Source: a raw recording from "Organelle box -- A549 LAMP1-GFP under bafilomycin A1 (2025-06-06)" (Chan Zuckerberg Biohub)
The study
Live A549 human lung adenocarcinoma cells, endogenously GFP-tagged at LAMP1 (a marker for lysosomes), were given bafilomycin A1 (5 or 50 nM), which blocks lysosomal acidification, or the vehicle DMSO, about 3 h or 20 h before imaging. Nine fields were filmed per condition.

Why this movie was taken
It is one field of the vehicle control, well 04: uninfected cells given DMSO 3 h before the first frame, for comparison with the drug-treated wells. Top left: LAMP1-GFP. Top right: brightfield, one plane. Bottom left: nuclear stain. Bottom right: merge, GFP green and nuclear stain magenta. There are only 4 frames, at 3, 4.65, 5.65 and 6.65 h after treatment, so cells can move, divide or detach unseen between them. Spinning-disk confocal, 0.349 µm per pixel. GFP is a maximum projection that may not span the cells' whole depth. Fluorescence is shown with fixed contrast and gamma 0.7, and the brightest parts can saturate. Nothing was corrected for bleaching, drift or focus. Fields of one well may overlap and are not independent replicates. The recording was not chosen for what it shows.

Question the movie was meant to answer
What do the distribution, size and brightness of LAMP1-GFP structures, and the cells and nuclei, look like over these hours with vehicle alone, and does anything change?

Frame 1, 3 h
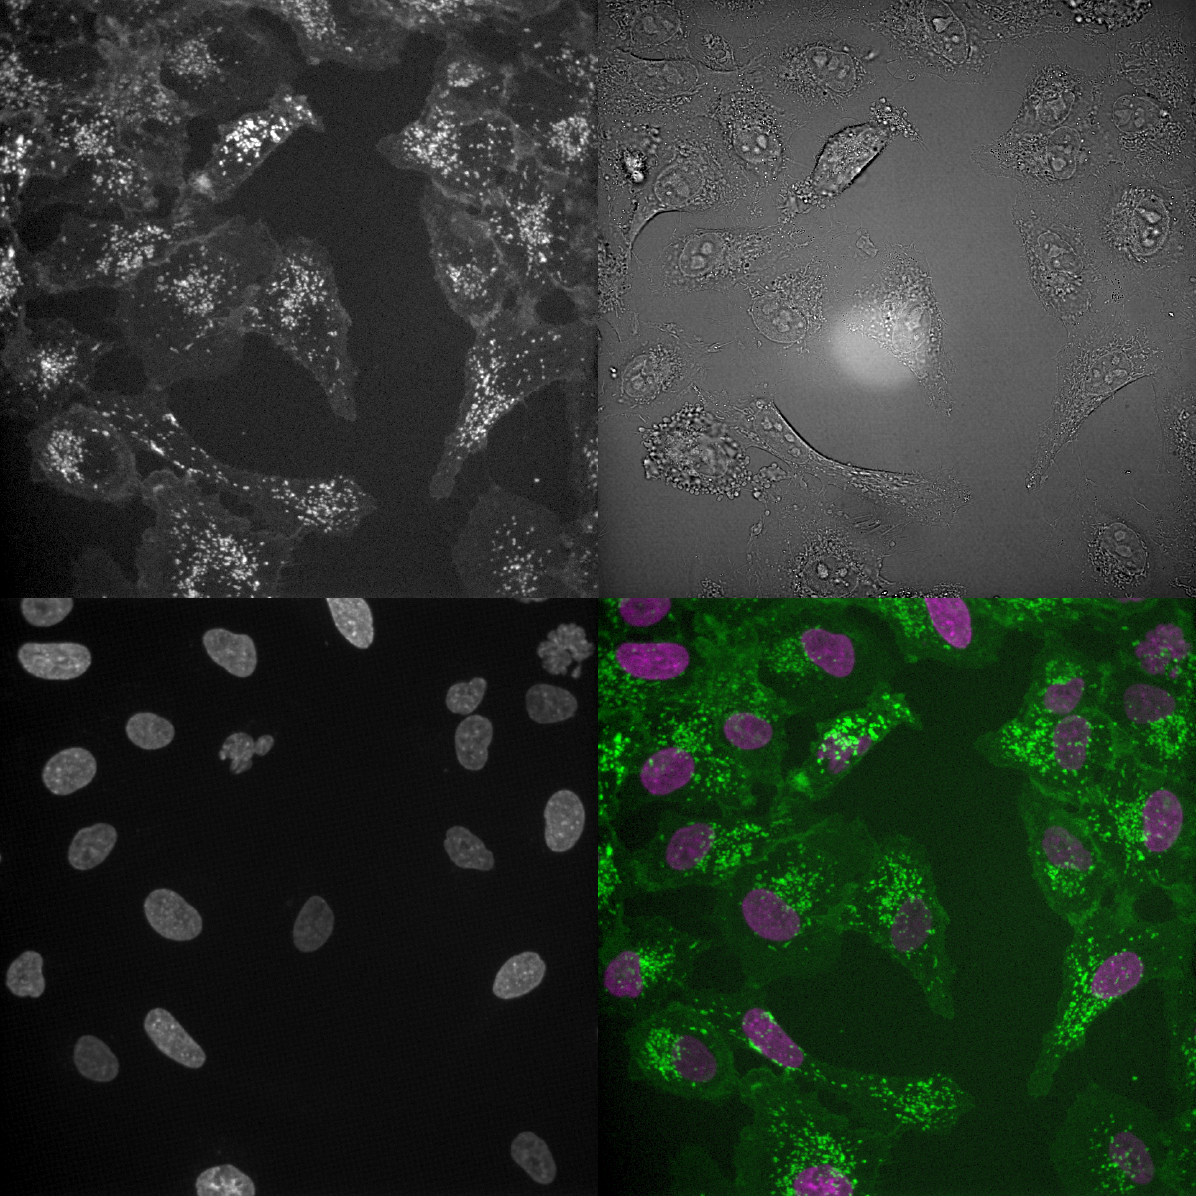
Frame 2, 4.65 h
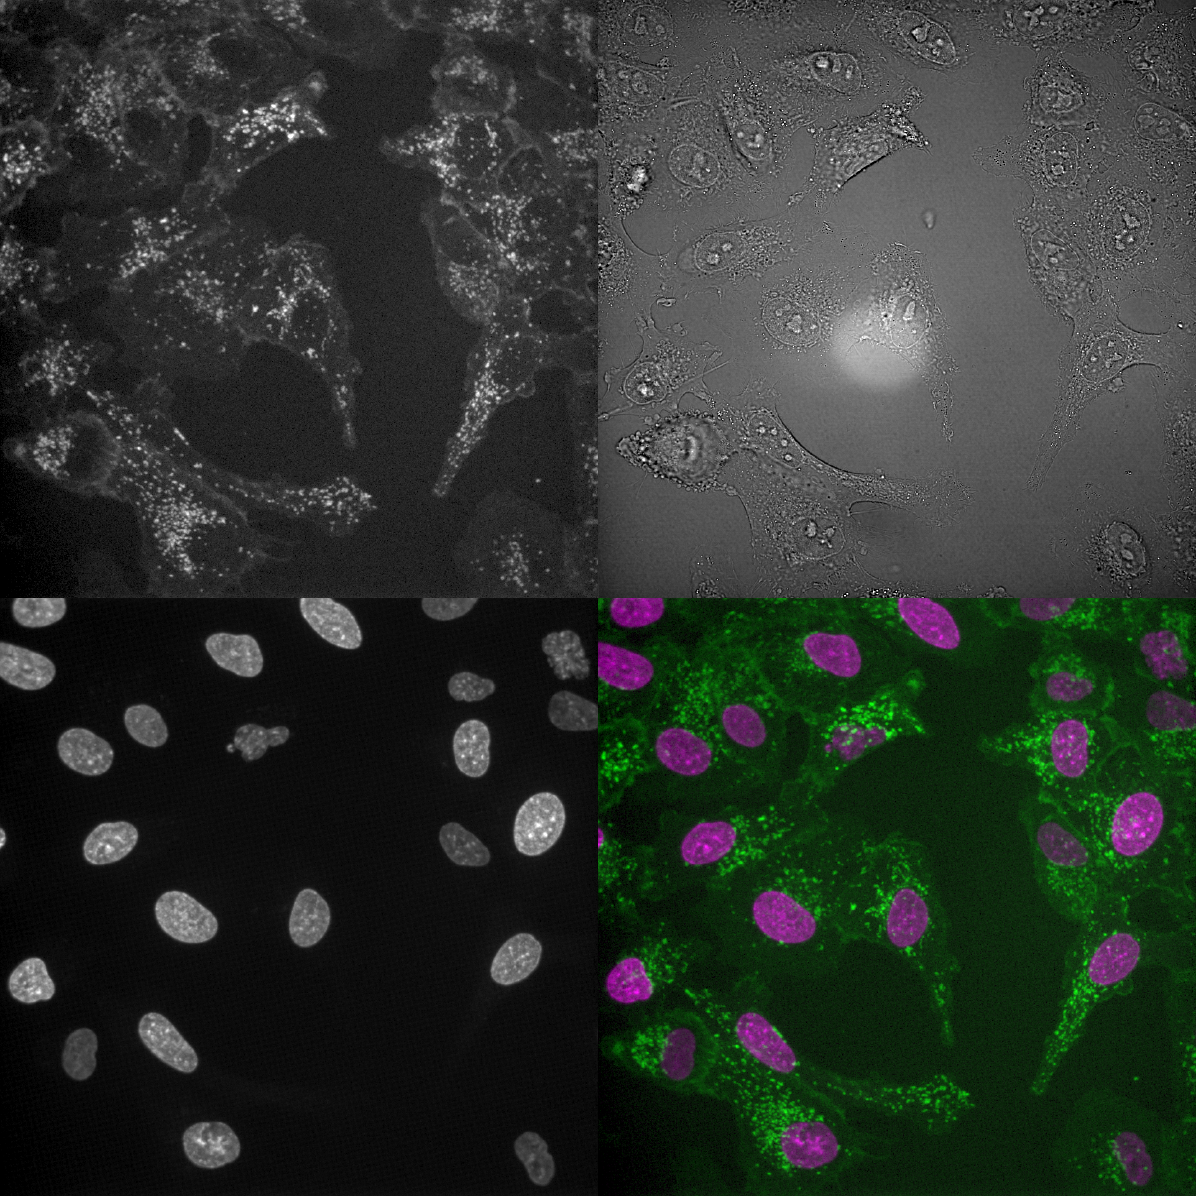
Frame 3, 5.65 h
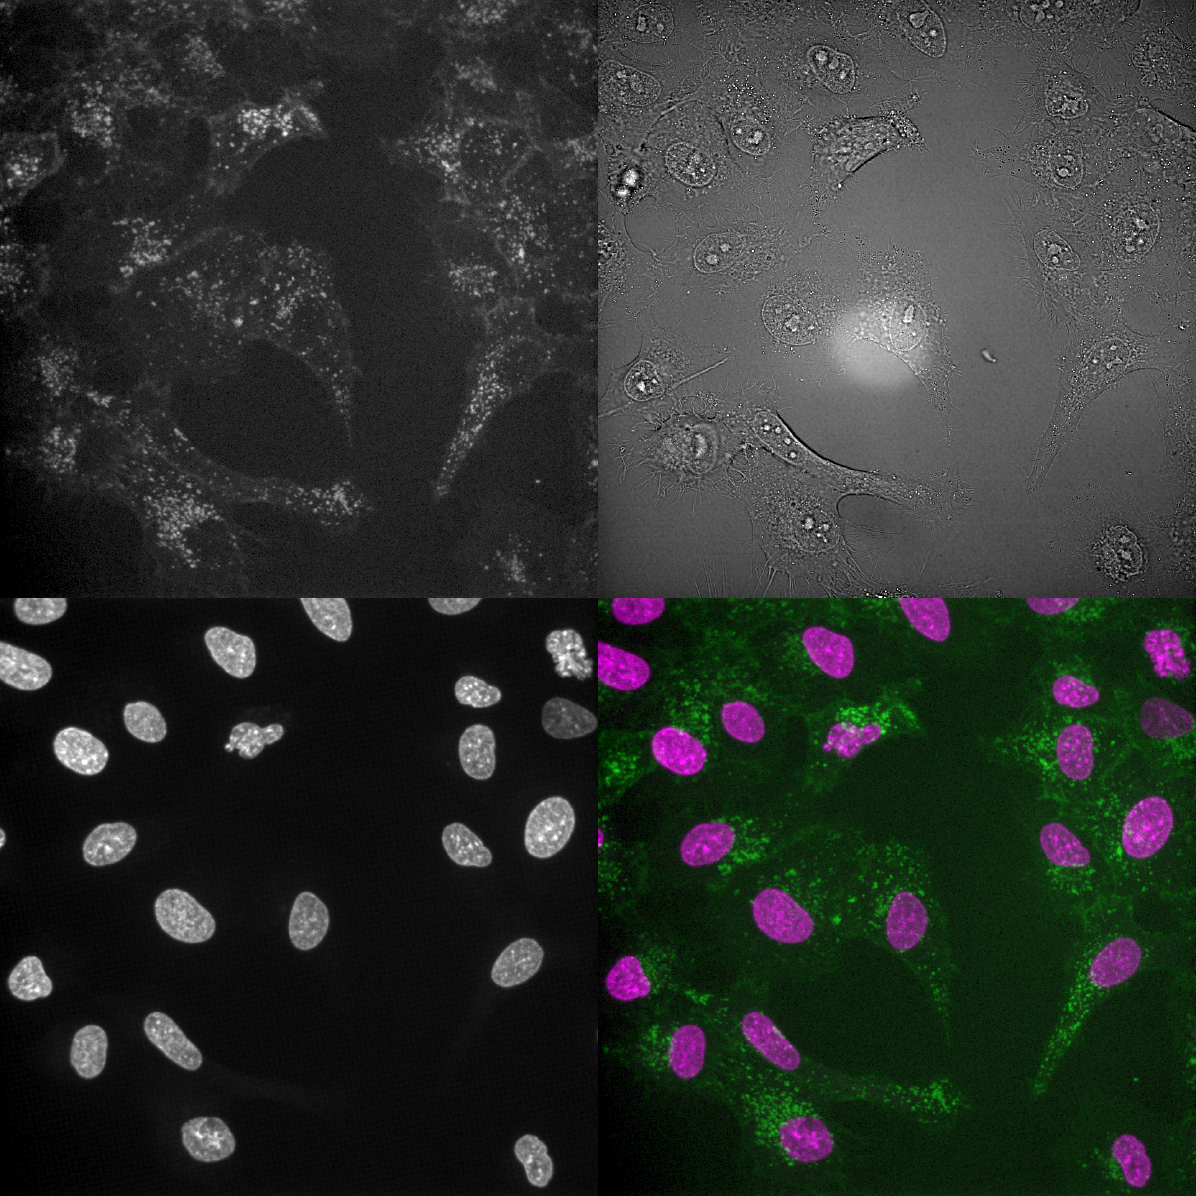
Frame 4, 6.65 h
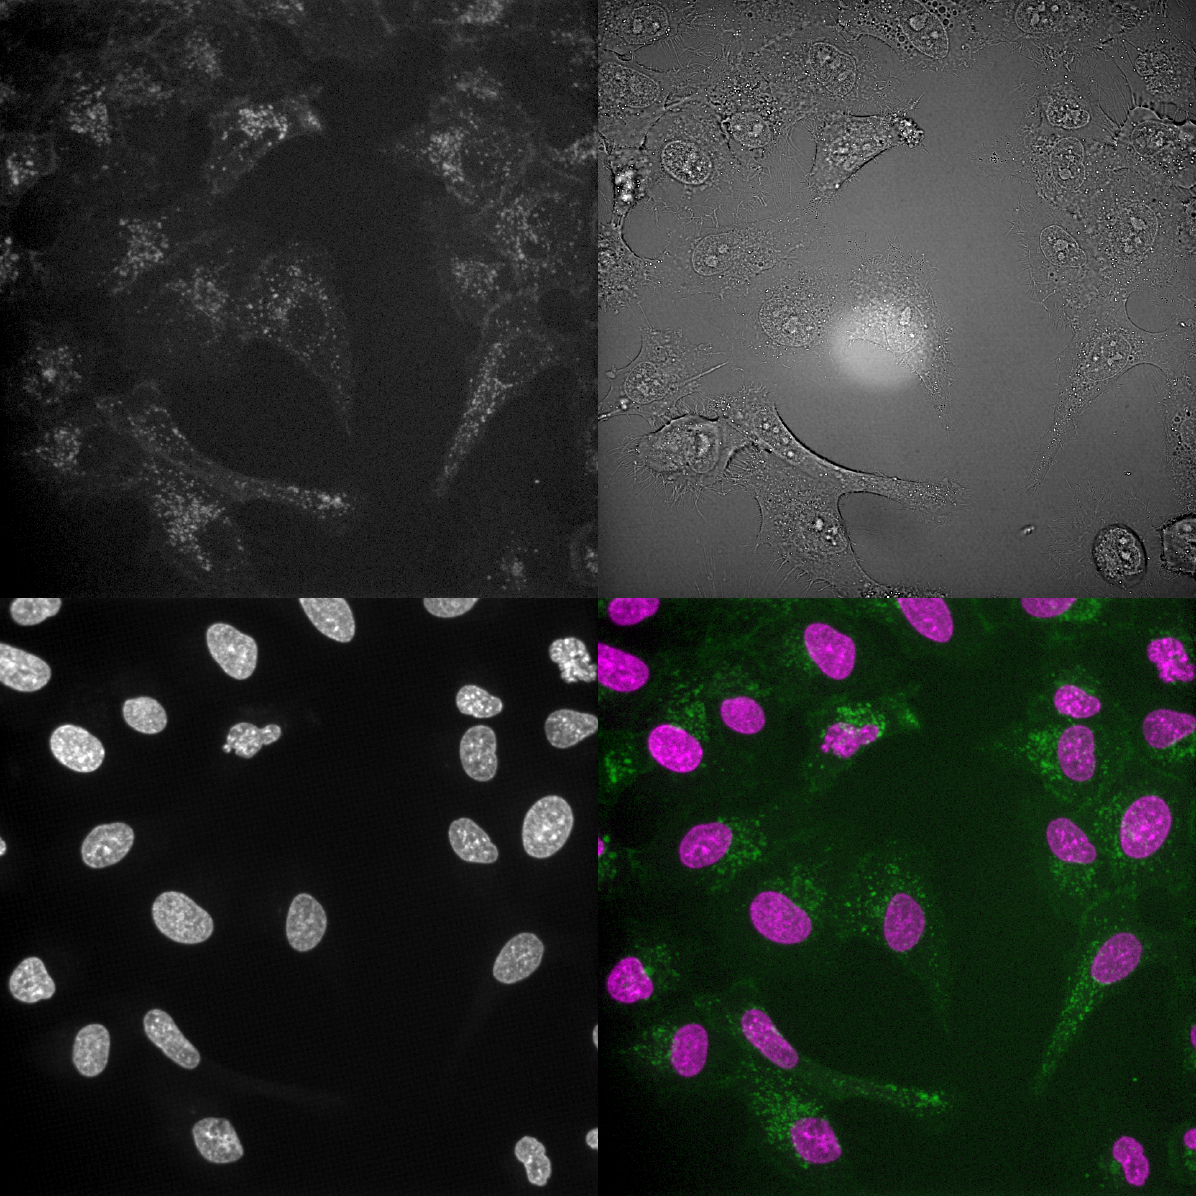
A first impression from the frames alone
Cell displacement is almost confined to the first interval, then most nuclei stay nearly in place. Seen: between 3 and 4.65 h several nuclei shift by a visible fraction of their own width. An upper-left nucleus and the bottom cell move clearly, the lobed nucleus shifts, and a small bilobed nucleus on the right turns. From 4.65 to 6.65 h the same nuclei sit almost where they were, with nearly unchanged orientation. The first interval is longer (1.65 h against 1 h), but that alone does not seem to explain the difference. The slowdown overlaps with rising nuclear stain and falling LAMP1-GFP. Inference: motility may be suppressed field-wide by light dose, dye, temperature or medium. This also weakens lobe persistence as evidence of healthy cells, because ordinary nuclei also keep their shape and position in that period. The notes call the cells motile and do not report this slowdown.

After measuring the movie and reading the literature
Control lung cells slow down while being imaged
In all five fields examined from the 3 h wells, with or without drug, most tracked nuclei (58 of 71) moved less in the last two hours than in the first 1.65 hours, while the nuclear dye brightened and the green signal faded; the cause was not tested, but stress from imaging or staining is the likeliest.

The cause of this slowdown cannot be tested here: the archive has no unimaged, unstained or low-light control. The slowdown itself is real.

Sixteen nuclei were followed through all four frames of the vehicle field. Twelve moved further in the first 1.65 h than in the next 2 h (medians 3.62 and 2.10 µm, p=0.022). Per hour the medians were 2.19, 1.29 and 0.90 µm. A measure that ignores drift, displacement relative to the other nuclei, agrees (13 of 16), and changing the segmentation threshold or linking distance does not alter the result. Nuclei also turned less. The first reader's 'almost confined' is too strong, because slow movement continues.

Four other fields from the 3 h wells, two vehicle and one at each bafilomycin dose, go the same way. Together 58 of 71 nuclei moved further early, so bafilomycin is not needed. The support is uneven. The 5 nM field is borderline (p=0.055) and does not slow between its last two intervals; the 50 nM field is p=0.066 per hour; and one vehicle field loses significance if fast steps are forbidden (3 of 6). The 20 h vehicle field does not show the pattern (3 of 12). Its cells barely move from the start, and by frame 4 most have rounded and blebbed.

Other changes were seen alongside. In the five 3 h-well fields nuclear stain rose 2.2- to 3.0-fold and GFP fell 32-40%. By eye, fringes of retraction fibres replace broad cell edges in several fields. Some cells were already blebbing in frame 1, so not all stress began with the filming.

My inference, at about even odds, is that imaging light with the DNA dye progressively suppresses migration. Against it, stain level did not significantly predict movement, either per cell or across six fields (rho=-0.6, p=0.21). Temperature, CO2 or an early burst after a medium change remain open, and four wells cannot separate them.

The nearest paper I opened, PMC8718804, already uses loss of motility as a readout of phototoxicity, though it also finds that moderate light can speed cells up. PhotoFiTT (PMC12738901) shows cellular activity falling under near-UV and blue light. What is left is only a new instance, in these A549 fields.

The practical point is a caution. In the six fields examined, later frames may not show undisturbed cells, so falling GFP or steady nuclear position should not be read as healthy baseline without a viability control. Filming sister fields only at the end, with and without dye, would decide it.

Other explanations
1. Other session conditions (temperature, CO2/pH, evaporation, or an early burst of movement after a medium or dye change): not tested, not excluded. About 25%.

2. DMSO or handling itself: no untreated well exists, so not excluded. About 6%.

3. Bafilomycin: not needed, since three vehicle fields show it (35 of 41 nuclei). Under 1% for this movie.

4. Crowding or contact inhibition: disfavoured in the main field, where an open gap stays unfilled; not measured elsewhere. About 5%.

5. Longer first interval: rejected by the 1.65 h against 2 h comparison. About 3%.

6. Stage drift: rejected in the main field by relative displacement (13 of 16) and falling rotation. About 2%.

7. Linking bias: dropped nuclei are a real loss (second DMSO field keeps 11 of 23). A 30 px limit, which forbids fast steps, weakens that field to 3 of 6, p=0.22; an 80 px limit gives 15 of 17. The main field is stable at all limits. About 3%.

About 5% is left for causes not listed.

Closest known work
NEAREST: PMC8718804 (passages opened). PC3-GFP cells tracked under blue light; median speed falls at high intensity, and motility is proposed as a phototoxicity readout. Same: reduced movement as a sign of light stress. Differs: other cell line, no DNA dye mentioned in the passages read, controlled light, tracking over 24 h. It also reports that moderate light raised motility, which a simple dose story does not predict. What is left as new is only that this particular A549 dataset, vehicle fields included, shows a slowdown.

PMC12738901, PhotoFiTT (passages opened): near-UV and blue light lower label-free cellular activity over 7 h. Same: activity falls over hours. Differs: CHO/HeLa, known dose, activity is shape change.

PMC11468280 (passages opened): abstract says Hoechst 33342 at 57 nM significantly inhibits proliferation, while a later passage calls a reduction at that dose insignificant; phototoxicity not excluded for high-resolution objectives. Same: live DNA dye toxicity. Differs: no motility arrest in passages read; the dye here is unnamed.

PMC5962532 (abstract only): SiR-Hoechst causes DNA damage responses and G2 arrest. PMC11567556 (abstract only): light-induced damage in imaged organoids.

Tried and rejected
- Brightfield specks as plate-fixed landmarks: rejected, since zero-shift specks recur at identical pixel positions in different fields and are optics or sensor dirt. Median shift and drift-free relative displacement were used instead.
- First four-frame track table: faulty drift estimate (median position, not median displacement); replaced by a check.
- Stain against movement, per cell and per field: no significant relation.
- 20 h field: increase in displacement is not read as migration, because cells round up and collapse and tracks are few; it even reverses to 4 of 6 under a 30 px limit.

